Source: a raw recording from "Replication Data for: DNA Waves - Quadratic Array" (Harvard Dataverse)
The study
Cell-free polymer biophysics. Solutions of purified, stained DNA are driven by pressure through a microfluidic channel holding a square array of fixed micropillars. DNA length (1 to about 166 kbp), concentration, buffer and pressure vary between recordings. Nothing is alive or enzymatically active.

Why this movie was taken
It is one of a series at different pressures; nobody chose it for what it shows, and it may be uneventful. Phage lambda DNA (48.5 kbp), 100 ng/uL in 5x TE with beta-mercaptoethanol (inferred 3%), nominal 622 mbar; when pressure was switched on or off is unknown. Single-panel widefield fluorescence, 10x, mid-array (inferred). Grey is DNA-bound dye (YOYO-1 per the paper), roughly following local DNA amount and illumination; pillars (about 18 um pitch) and walls are dark. About 1.60 um/pixel (inferred). 225 consecutive raw frames, 21.0 ms apart, 19 ms exposure, 27.62 to 32.33 s of a 60 s recording. Flow direction is not recorded; fluid can pass several pillars between frames, and single molecules are not resolved. Contrast is fixed within this movie, gamma 0.8, and not comparable with others.

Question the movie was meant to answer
How is DNA fluorescence distributed among the pillars at this pressure, and does the distribution change over time or stay uniform?

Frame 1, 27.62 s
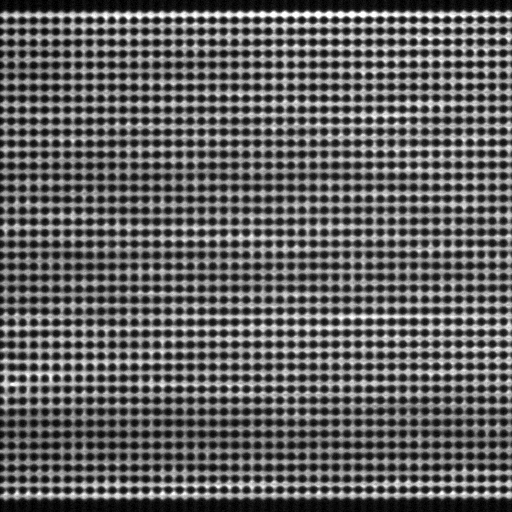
The system is a crowded solution of lambda DNA being pushed through a forest of fixed pillars. Each 48.5 kbp molecule is a flexible coil roughly a micrometre across at rest, with a contour length of about 16 µm or somewhat more with dye bound, close to the pillar spacing. At 100 ng/µL the coils are only just crowded enough to touch: a related study puts 400 µg/mL at about four times the overlap concentration [PMC10893274]. Flow past pillars repeatedly shears and stretches them, while thermal motion pulls them back into coils. In other polymer solutions, when stretching outpaces relaxation, stored elastic stress can destabilise flow even without inertia. The recording asks whether the DNA stays evenly spread at this pressure or gathers into patterns that change.

The DNA already fills the whole array, but not evenly. It is brightest in the open lanes and dimmer in the gaps between successive pillars of a row; such sheltered gaps are known to become DNA-poor dead zones in flow [PMC10603618], though blur adds to the contrast. Streaks extend along several lanes, a dim band lies towards one wall, and the lanes next to both walls are bright. At the left edge, DNA is concentrated around the first pillars and fills about seven gaps beyond them. One frame cannot establish flow, its direction or whether the streaks persist.

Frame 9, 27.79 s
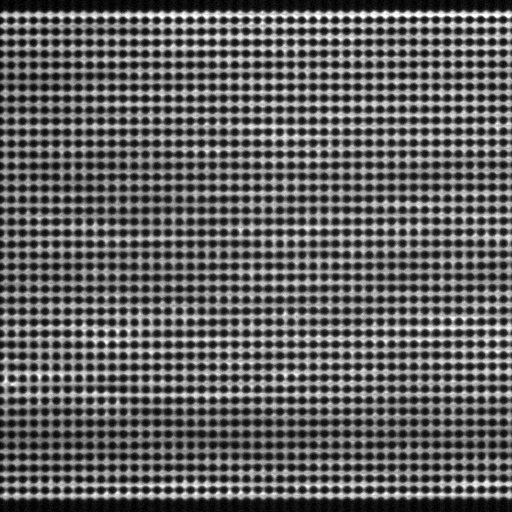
The DNA solution is flowing away from the left edge: the pattern of DNA-rich and DNA-poor stretches along the lanes reappears about 7 pillars further on in each successive frame, roughly 6 mm/s at the inferred scale. Diffusion cannot do this, since a lambda coil in dilute solution would need minutes to wander one pillar spacing. The fluid passes more than six pillars during one exposure, so much of each streak's length is motion smear, and the long streak in the lane about a third of the way in from the lower wall has simply been carried on.

DNA in the gaps between successive pillars of a row behaves quite differently. It stays for several frames, as expected of slow or recirculating dead zones that trade DNA with the lanes. Filled and empty gaps alternate in ripples about 5–6 pillars long along each row, and these drift the other way, upstream, at about 20 pillars per second.

The broad layout barely changes: DNA fills every lane, the dim band near the lower wall remains, and both wall lanes stay bright. DNA around the first pillars at the left edge holds its place, with about seven gaps behind it filled, so it lies at the head of a trailing wake rather than being a single snagged spot.

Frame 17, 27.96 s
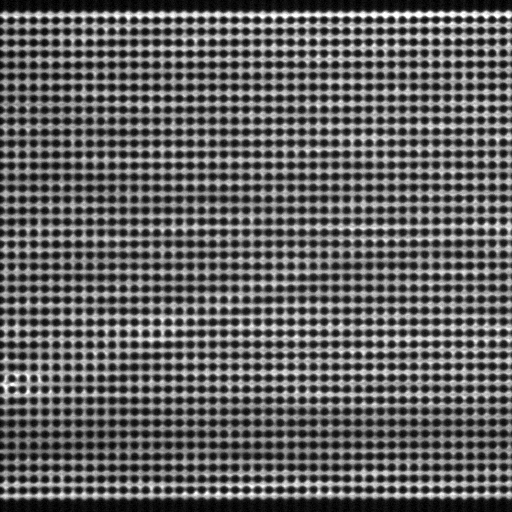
A slow structure has formed downstream of the left-edge site while the stream keeps rushing past it. DNA fills the gaps along an oblique arm that starts near the site and climbs lane by lane away from it, reaching about 13 pillars in by 27.85 s and nearly 30 by 27.96 s. The patch noted higher in the array is part of this arm. It stays recognisable for many frames although the fluid crosses 7 pillars in each, so DNA must be passing through it: it is a zone of sheltered gaps that keep their DNA, not a parcel being carried. Something lodged at the site could divert the stream sideways, with the disturbance spreading as it is carried downstream.

At the site, DNA outlines individual pillars and fills the gaps behind them. Those gaps lose part of their DNA around 27.85 s and regain it by 27.94 s, while the bright core beside the first pillar holds. One molecule could not do this; an entangled clump with a slow wake behind it could.

Elsewhere, DNA fills every lane, streaks are swept along, and short ripples of filled gaps drift slowly upstream in most rows.

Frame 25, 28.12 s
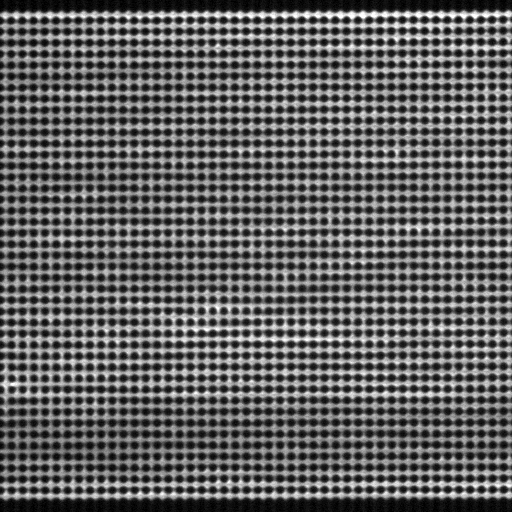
The oblique arm above the left-edge site strengthens and creeps downstream. In its lower lanes, the outer rim of the DNA-filled gaps moves from about 10 pillars in at 27.83 s to about 15 by 28.14 s, close to 0.3 mm/s, some twenty times slower than the fluid. A parcel carried by the flow would have left the field within a few frames. The apparent backward steps are brightness shifting within the arm as neighbouring gaps fill and empty; its rim does not retreat. By 28.10 s the bright gaps step obliquely across many lanes, so the disturbance links rows. Elastic stress in stretched coils could couple them, but sideways diversion of flow around an obstruction would also give a slanted arm.

From the arm's lower side, a long DNA streak extends away from the left edge, which is downstream.

At the site, the row of gaps just above the core stays filled for eight or nine pillars, while the row just below empties to about three. The core itself persists, so DNA is exchanged around a retained body. Elsewhere the solution remains broadly even, with the same fast streaks and upstream-drifting ripples.

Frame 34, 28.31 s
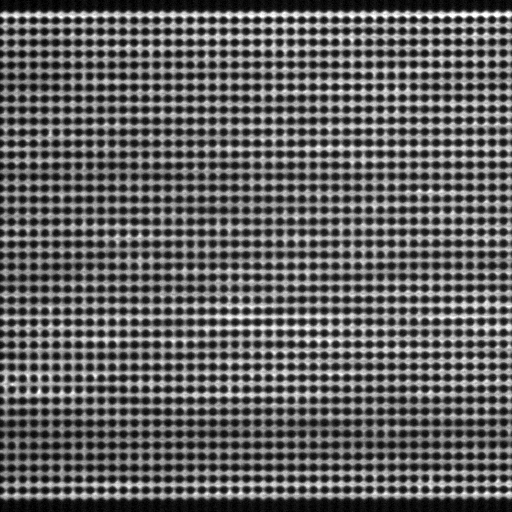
The oblique arm reaches its greatest extent and then begins to empty. Around 28.19 s DNA-filled gaps run from near the site to nearly 30 pillars in and about ten rows higher, with the rim still edging downstream. After about 28.25 s the arm loses contrast, and by 28.31 s its inner part is back close to the surrounding level, with enrichment remaining mainly in a few lanes further out. The apparent splitting and the returning patch are parts of one slow arm filling and discharging, so a separate chance arrival for each patch is not needed. In similar arrays at higher DNA concentration, gap vortices go through cycles of accumulating and shedding DNA [PMC10893274]; here a whole line of gaps appears to discharge within about 0.1 s, though the cause is not visible.

At the left edge, the upper row of gaps stays filled to seven or eight pillars throughout. The lower row, nearly empty around 28.19 s, refills to about six pillars by 28.31 s. The two sides of the site therefore load separately, around a core that stays put. Elsewhere, DNA remains broadly even, with short-lived streaks and slow ripples.

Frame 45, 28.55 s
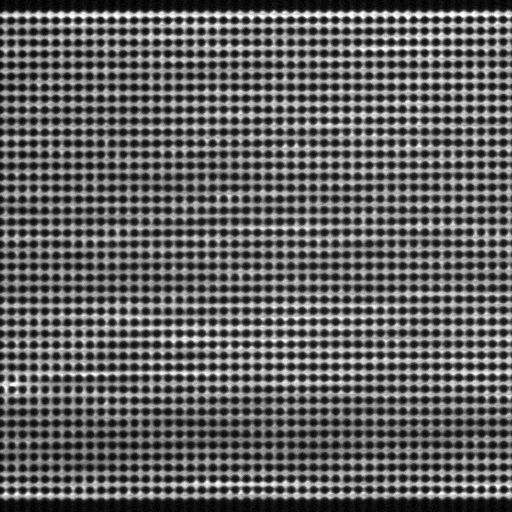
The left-edge site sheds DNA into the flow. The row of gaps just above the core is exceptionally full at 28.42 s, then empties between about 28.48 and 28.52 s until only one to three gaps remain filled, while the row below the core fills. From about 28.50 s a narrow streak appears in the lane bordering the emptied row, and by 28.55 s it extends roughly 20 pillars. That is about 20 lambda contour lengths, and several times the smear of one exposure, so it contains many molecules. Since the fluid moves away from the left edge at about 7 pillars per frame, this is the place and timing expected of stored DNA washed out of the gaps and drawn downstream; a rich parcel passing by chance is less likely but not excluded.

The oblique arm empties completely: by about 28.45 s the gaps that had held DNA are at or below the surrounding level. The stored DNA is therefore lost from a long line of gaps as well as from the site, and the core beside the first pillar is what survives. Elsewhere, DNA remains broadly even.

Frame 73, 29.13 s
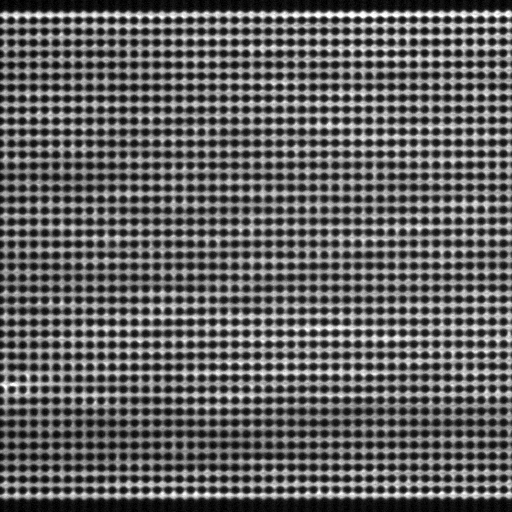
The array stays in its discharged state for about half a second. The oblique arm above the left-edge site remains near the surrounding level, and only weak DNA loading appears on the opposite side, where a lower arm steps towards the near wall around 29.0 s. Two arms opening away from the site make a V-shaped wake, as an obstruction shedding disturbed fluid to both sides would. The roughly 20-pillar streak is gone by 28.65 s, which is expected at about 6 mm/s: the fluid crosses the whole field in about six frames.

The site itself refills quickly. DNA fills six to eight gaps on both sides of the core from about 28.60 s, the upper row thins around 29.0 s, and it recovers by 29.11 s. A core that survives for about 1.5 s while its outer DNA comes and goes fits a fixed retention site, probably an entangled clump with slow fluid behind it.

Away from the wake, filled gaps keep forming ripples that drift slowly upstream along each row, opposite to the fluid. Such a pattern cannot be carried DNA; probably each filling or emptying gap alters the supply to its neighbours.

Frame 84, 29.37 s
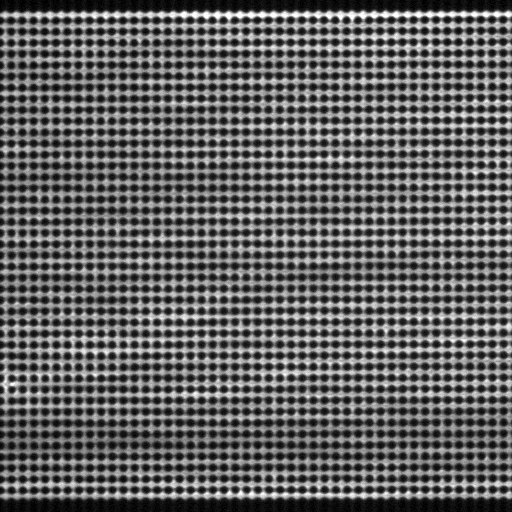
The oblique arm above the left-edge site is reloading with DNA. From about 29.2 s the gaps in the nearest few rows brighten to roughly a sixth above the surroundings, and their filled zone reaches about 12 pillars in, with a sharp dark rim beyond it. It returns to the same lanes it occupied before emptying, so this is a fixed feature of the flow around the site that stores and loses DNA, not a chance gathering. DNA fills every lane elsewhere, and the dim band near the lower wall remains.

The site keeps its core. The row of gaps above it stays filled for six or seven pillars, while the row below fluctuates from two or three to eight. No long streak leaves it, so any loss is small and quickly carried off.

In dilute watery solution, a stretched lambda coil relaxes in roughly 0.1 s, and crowding slows this; a related study of the same DNA in such arrays worked with 1.43 s [PMC10893274]. At about 6 mm/s a coil meets a new pillar every 3 ms, long before it can relax. Elastic stress should therefore be substantial, though fluorescence does not measure it directly.

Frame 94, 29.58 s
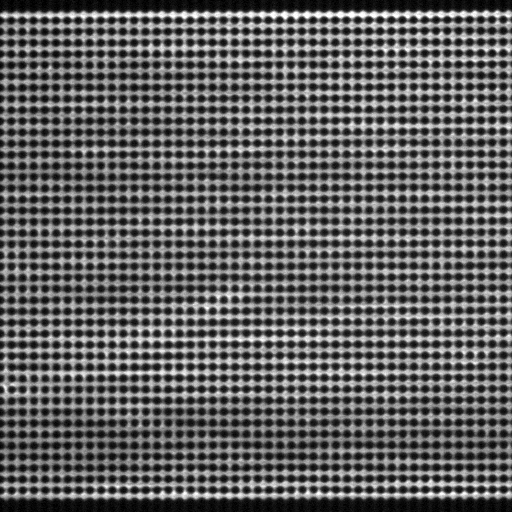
Both arms of the wake now fill with DNA. At 29.47 s bright gaps climb obliquely from the left-edge site across three or four lanes to a patch about 13 pillars in, and the enrichment then appears progressively further out, until by 29.58 s a compact patch outlines pillars about 20 pillars in. Around 29.53 s a matching line of filled gaps steps the other way, towards the lower wall, so the site sits at the apex of a V that opens downstream. The outward spread takes about 0.1 s and is slower than the fluid, as would happen if gaps fill one after another while DNA streams past them. Growing brightness along an arm that is already there could look similar.

The symmetry matters for the cause. A rich patch of supply would brighten lanes on one side only, whereas an obstruction that diverts flow to both sides would give two arms. Elastic stress passing between neighbouring rows of stretched coils may help hold them.

The site stays filled, with DNA in about seven gaps above the core and a variable number below. Elsewhere, DNA remains broadly even, with ripples drifting upstream.

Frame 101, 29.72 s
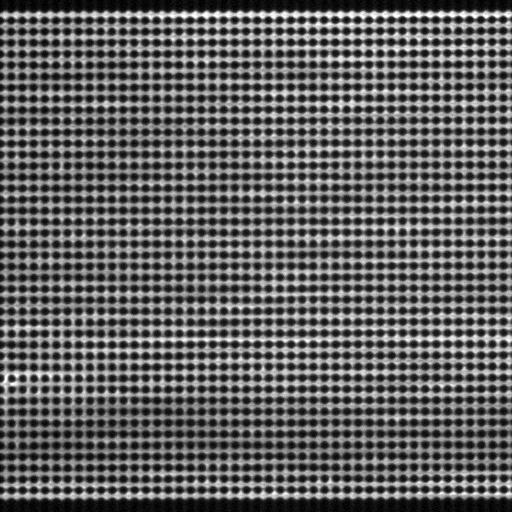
The upper arm of the wake keeps its DNA while the left-edge site refills. At 29.60 s the gaps about 18–20 pillars in are still filled, and through 29.64 s the enrichment sits at 19–21. Gaps roughly five pillars nearer the site and a few lanes lower brighten at the same time, so several parts of the same arm are loaded together; nothing needs to have stepped backwards. Its outer edge creeps downstream by only a pillar or two over the interval, against about 45 pillars travelled by the fluid. Contrast falls slowly by 29.72 s.

The site becomes as full as at any time so far. From about 29.62 s DNA builds up on both sides of the core, and by 29.70–29.72 s it fills about eight gaps above and eight or nine below, with the brightest DNA ringing the first pillar. Retention therefore occupies a neighbourhood of pillars, as expected of an entangled clump with a slow wake.

A streak repeatedly brightens one lane about a third of the way in from the lower wall, bordering the wake, where shed DNA would be drawn out. Elsewhere, DNA stays broadly even.

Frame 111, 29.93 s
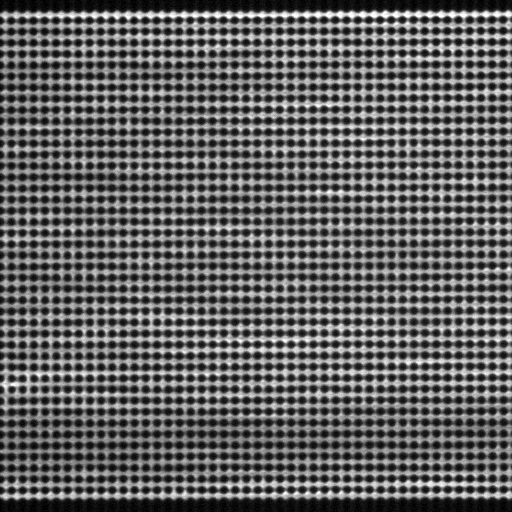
The wake discharges again. The upper arm thins from about 29.76 s, and by 29.93 s its gaps are back at the surrounding level, as they were near 28.45 s. The sharp rim that had crept outward in the nearest rows is lost within about 0.1 s. Slow loading followed by quicker loss points to storage in sheltered gaps that fails along a whole line, probably when the slow fluid there is washed out; the trigger is not visible.

The left-edge site follows shortly after. DNA fills about eight gaps above the core until about 29.87 s, then thins by 29.93 s, with its brightest part on the lower side of the first pillar. The core itself remains.

Above the site, short DNA-rich patches appear progressively further from the left edge, then nearer again. Successive parcels carried downstream do this, since one parcel crosses the field in about six frames. Higher in the array, lane streaks pass equally fast, while the gaps between pillars hold regular ripples that drift upstream and are shared weakly between neighbouring rows.

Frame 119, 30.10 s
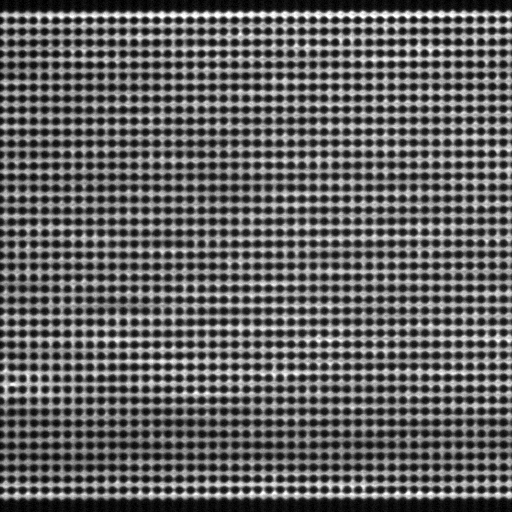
The left-edge site refills while the arms of its wake stay empty. The row of gaps above the core thins to about five pillars by 29.99 s and regains seven by 30.04 s; the row below, down to a single filled gap at 29.97 s, also refills to six or seven by about 30.06 s. A core lasting over 2 s with such quick outer exchange still favours retained DNA fed by the stream. The refill takes about 0.1 s, in which the fluid passes some 35 pillars, so the gaps collect DNA from a large volume of passing solution. This is close to the time lambda coils need to relax in dilute solution, so elastic stretch and recoil could set the pace, though irregular supply could too.

The oblique arms remain near the surrounding level, so filling of the site does not by itself load the wake. In the lower half, several separate streaks lie in different lanes at once and are carried downstream at about 6 mm/s. Higher up, DNA remains broadly even in the lanes, with slow upstream ripples in the gaps.

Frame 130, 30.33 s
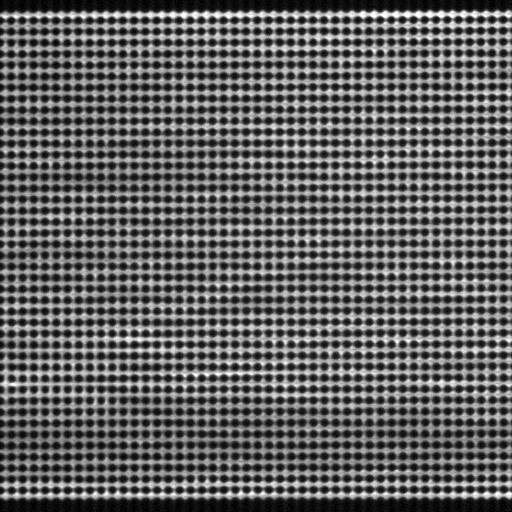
The two sides of the left-edge site part company. DNA fills about seven gaps on both sides until about 30.25 s; then the row above the core empties to about three, while the row below stays filled for seven. The bright core beside the first pillar persists. A uniform drop in DNA supply would thin both rows, so the loss is local: the slow fluid on one side has probably been washed out or displaced while the other side stays sheltered, perhaps as a retained clump shifts. The filled phase lasts more than 0.1 s, so the exchange has no fixed rhythm.

Two stronger streaks lie in separate lanes above the site by 30.33 s, several pillars in from the edge. They are DNA-rich parcels being carried downstream at about 7 pillars per frame, probably including DNA lost from the site. The upper arm of the wake is not loaded, and the lower arm only slightly.

Elsewhere, lane streaks come and go with the stream, the gaps carry slow upstream ripples, and the overall distribution remains broadly even.

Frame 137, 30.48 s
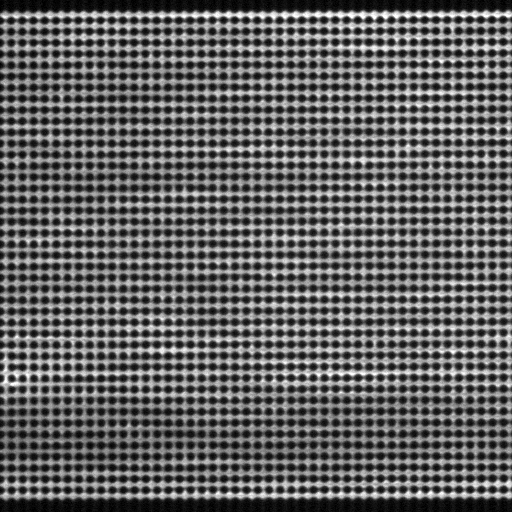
The row above the left-edge core stays nearly empty of extra DNA until about 30.46 s, then begins to refill. Only two or three gaps are filled there, while the row below mostly keeps seven or eight. From 30.44 s the core thickens, and by 30.48 s DNA rings the first two pillars and reaches towards the lane above. The core has now outlasted nearly 3 s of changing stream, so a retained clump trading DNA with slow fluid behind it still fits best.

The stronger streak seen at 30.33 s is swept away: enrichment in its lane appears further and further from the left edge, about 12 pillars in at first and around 35 by 30.44 s. Across the array the lane pattern shifts about 7 pillars per frame here, close to 6 mm/s, so some of the matches along this lane must be successive parcels. A bright stretch nearer the edge at 30.46 s is the next one arriving.

Neither arm of the wake is strongly loaded; elsewhere DNA stays broadly even.

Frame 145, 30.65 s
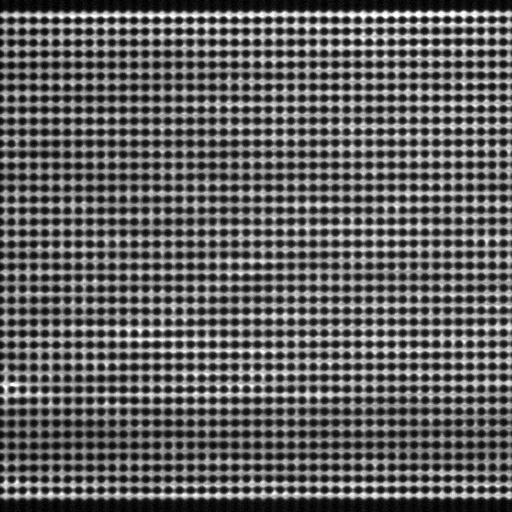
The left-edge site briefly loses outer DNA on both sides. Six or seven gaps are filled above and below the core from about 30.54 s, then both rows drop at 30.62–30.65 s, the upper to the first gap and the lower to two or three. By 30.65 s the upper row is already refilling, and the brightest DNA lies about one lane lower than at 30.48 s. The core never disappears, as a shifting clump with a leaky sheltered wake would behave.

The stream beyond keeps moving away from the left edge. A streak about 30 pillars in at 30.48 s is matched in the same lane by one roughly nine pillars further out a frame later, a little more than the average shift of about 7 pillars, and it then leaves the field.

A DNA-rich patch spanning two neighbouring lanes sits 11–17 pillars in from 30.63 s and shifts little by 30.65 s. The lane fluid moves several pillars in that time, so the patch is either DNA held in the gaps or a new parcel arriving. Elsewhere DNA stays broadly even.

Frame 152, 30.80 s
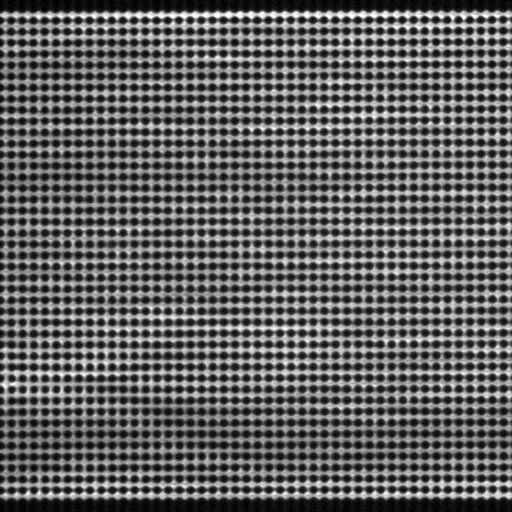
The left-edge site fills again on both sides, and the lower arm of its wake starts to load. DNA fills about six gaps above the core and seven below by 30.75–30.80 s, with the lower row the fuller, while the core hugging the first pillar at 30.67 s becomes less concentrated. At the end of the interval, filled gaps step obliquely from the site towards the lower wall, out to nearly 20 pillars. Retained DNA spreading into the slow fluid could do this, as could DNA captured from the stream; the core's fading leans slightly towards the first.

The two-lane patch from 30.65 s is mostly gone one frame later, so it was probably a passing parcel. Another enrichment follows in nearly the same lanes: centred about 12 pillars in at 30.73 s, it becomes a longer streak around 17 pillars by 30.77 s, then disperses. Its slow start and downstream stretching suit DNA leaving sheltered gaps and being pulled into the lane, though successive parcels could look alike. Elsewhere, DNA remains broadly even.

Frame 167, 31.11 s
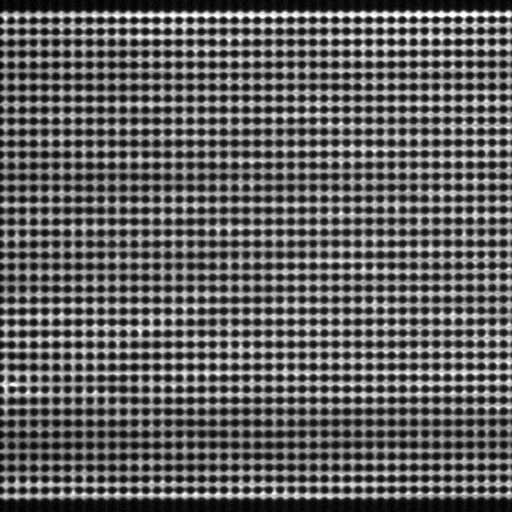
The lower arm of the wake is the main store of DNA in this interval. Filled gaps run obliquely from the left-edge site to about 18–20 pillars in, close to the lower wall, at 30.90 and 31.00 s, while the upper arm is weak until about 31.11 s, when both are visible. The two arms therefore load at different times, so they are not driven in step by one surge in supply; each side probably stores and loses DNA by its own local flow.

The site stays filled on both sides, seven or eight gaps long, until about 30.94 s. The upper row then thins to four or five gaps by about 30.98 s and recovers by 31.11 s, when the strongest DNA is again packed around the first pillar. The rebound shows no lasting depletion and fits retained DNA rearranging or being resupplied. The core has now lasted about 3.5 s.

The DNA-rich gaps roughly 10–14 pillars in at both 31.07 and 31.11 s lie on the upper arm. They hold their place while fluid crosses about 14 pillars, so this is stored DNA, not a passing parcel. Away from the wake, DNA remains broadly even.

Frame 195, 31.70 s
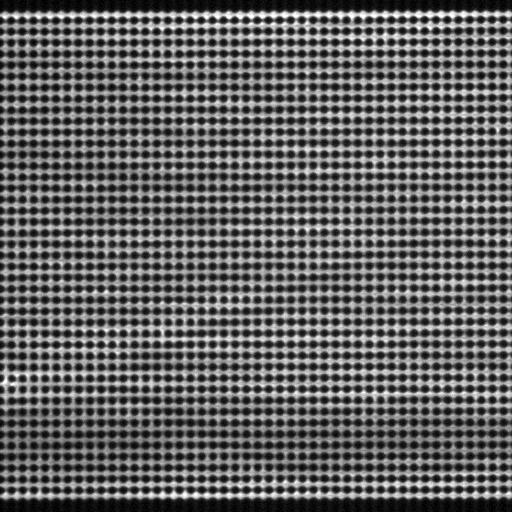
The wake loads strongly on both sides. DNA fills gaps 9–17 pillars in along the upper arm at 31.40 and 31.59 s, and by 31.63 s two lines of filled gaps open from the left-edge site, one climbing to about 20 pillars in and the other stepping down to the lower wall. In the nearest upper rows the rim of the filled zone creeps from about 8 pillars in at 31.3 s to 12 by 31.6 s, roughly 0.25 mm/s, while the fluid runs past at about 6 mm/s. These are the lanes that were loaded and emptied earlier, so the V is a recurring, nearly fixed pattern. A lodged obstruction would explain both its apex and its two arms. Elastic stress in stretched coils may stabilise the arms, but nothing here reports stress.

The row of gaps above the core empties to about three pillars near 31.30–31.40 s, then refills to seven or eight by 31.50 s. The core has persisted for about 4 s, brightest slightly higher at 31.70 s. Elsewhere DNA stays broadly even, apart from a long streak in the lane bordering the site.

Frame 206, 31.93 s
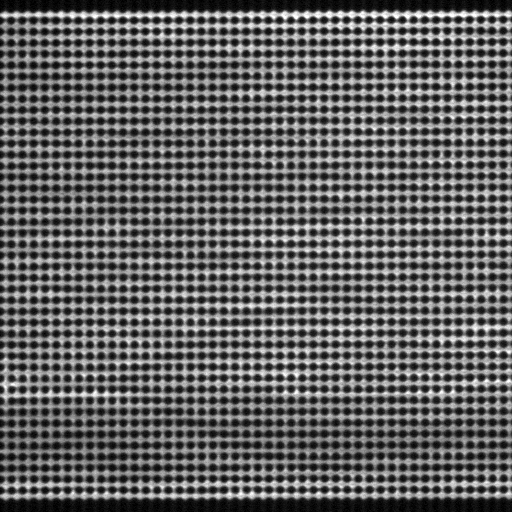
The wake stays loaded, with its DNA shifting along it. The inner parts of both arms remain about a fifth above the surroundings, while the outer upper arm fades from 31.76 s and the outer lower arm strengthens. The patch 21–26 pillars in at 31.78 s is the far end of the upper arm, still creeping downstream. What looks like an oblique series falling apart is therefore a change in which part of a standing V holds most DNA.

At the left-edge site, seven or eight gaps above the core are filled for most of the interval, and the core stays compact beside the first pillar. By 31.93 s a narrow streak runs about 11 pillars along the lane on the site's lower side, which also carries DNA-rich stretches about 25 and 36–40 pillars in. All lie downstream of the site, spaced as pulses would be if DNA were released every few frames into a stream moving about 7 pillars per frame. Uneven supply entering that lane is the alternative. Elsewhere DNA turns over as weak streaks and stays broadly even.

